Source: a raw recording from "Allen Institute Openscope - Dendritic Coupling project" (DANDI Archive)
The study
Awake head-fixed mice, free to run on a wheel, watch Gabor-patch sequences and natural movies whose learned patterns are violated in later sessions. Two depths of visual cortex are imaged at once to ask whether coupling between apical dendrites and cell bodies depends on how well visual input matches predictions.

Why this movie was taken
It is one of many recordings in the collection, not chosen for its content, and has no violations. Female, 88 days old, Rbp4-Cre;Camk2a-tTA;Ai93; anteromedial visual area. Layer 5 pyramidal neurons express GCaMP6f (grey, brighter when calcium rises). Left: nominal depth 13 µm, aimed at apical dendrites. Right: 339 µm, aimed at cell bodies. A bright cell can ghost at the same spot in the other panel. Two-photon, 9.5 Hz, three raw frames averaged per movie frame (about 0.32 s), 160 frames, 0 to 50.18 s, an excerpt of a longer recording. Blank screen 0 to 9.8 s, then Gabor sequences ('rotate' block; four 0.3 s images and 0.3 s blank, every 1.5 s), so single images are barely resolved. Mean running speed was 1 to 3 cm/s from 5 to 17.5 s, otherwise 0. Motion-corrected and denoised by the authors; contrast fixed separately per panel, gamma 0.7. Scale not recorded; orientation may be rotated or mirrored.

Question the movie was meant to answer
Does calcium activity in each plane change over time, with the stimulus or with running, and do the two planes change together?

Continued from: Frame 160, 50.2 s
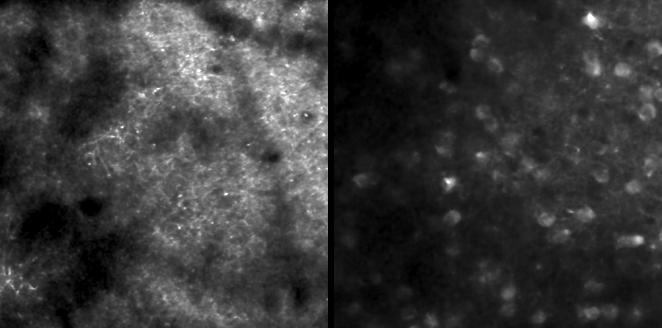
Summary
Layer 5 pyramidal neurons collect input on basal dendrites and in a superficial tuft. From other work, back-propagating and dendritic calcium spikes can link these compartments. Here GCaMP6f reports sparse bursts that pass between neurons, several of which fire repeatedly. With the screen blank and the mouse still, tuft branches and somata brighten together from about 0.6 to 2.5 s. Activity is staggered as running begins near 5 s and thins by 9.2 s. Two somata and several thin tuft branches rise at 9.5 s, just before Gabor onset (9.8 s), and dendrites light up along their lengths at 15.5 s. Activity continues after running stops near 17.5 s. Somata dominate at 25.2–31.9 s, including a cell with radiating dendrites at 30.6 s. Both compartments rise together at 41.7 s and peak at 42.0 s, and a large tuft event lasts from 44.8 s to about 45.8 s, peaking at 45.1 s together with a strong somatic burst. One small soma is bright at the end (50.2 s). Most extended tuft events fade within about a second, whereas somatic signals often outlast them.

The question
The movie answers partly. Change over time is clear in both planes. No relation to the stimulus is evident: activity precedes the Gabors (1.9–2.5 s), the burst nearest their onset begins before it (9.5 s), and somatic bursts show no clear preferred phase of the 1.5 s sequence. One soma that fires at least nine times, once under the blank screen, does so at scattered phases. Weak single-cell preferences could still be missed. Running has no evident sustained effect: activity is no higher during it than before or after, but there is only one slow bout. The planes sometimes rise together (1.9–2.5, 9.8, 24.0, 41.7–42.0, 45.1 s) and sometimes do not: somatic bursts lack comparable tuft events at 25.2 and 30.6 s, and tufts light up without a comparable somatic surge at 18.6 and 23.0 s. In primary visual cortex about 40% of layer 5 somatic events fade before the tuft, while only about 1% of tuft events lack a somatic one (PMC6974354), so unmatched tuft events here probably belong to somata out of view. No branch is traced to a soma, so coupling within neurons remains unanswered.

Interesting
1. Separate tuft branches ignite and fade together (the fork and straight branch at 15.5–16.1 s; the long dendrite and fork at 44.8–45.8 s). This could be a tuft-wide calcium spike in one neuron. I am moderately sure the events are regenerative, less sure each is one neuron. Tracing branches in a z-stack and imaging faster, with local calcium-channel block, would test this.

2. A branched process at the tissue edge stays bright from 0.0 to 50.2 s while other branches flicker, yet it brightens further for a moment at 14.5–14.8 and 44.2–44.5 s. It can therefore still signal on top of a high baseline, which favours strong indicator expression over a dying dendrite, though sustained calcium remains possible. The persistence is clear; the cause is unknown. Calcium-insensitive excitation, a structural marker and repeat imaging could separate these.

3. Two soma and tuft sets are candidates for single neurons. One edge soma fires with the same thick segment and thin dendrite at 23.7–24.0 and again at 41.7–42.0 s. Another soma's largest burst coincides with the long dendrite and fork at 44.8–45.4 s, while its smaller bursts at 2.8 and 43.2 s lit neither, as expected if only strong bursts engage the tuft. Confidence is moderate for the first and low for the second, which rests on one event; a z-stack tracing each trunk and a longer recording would test both.

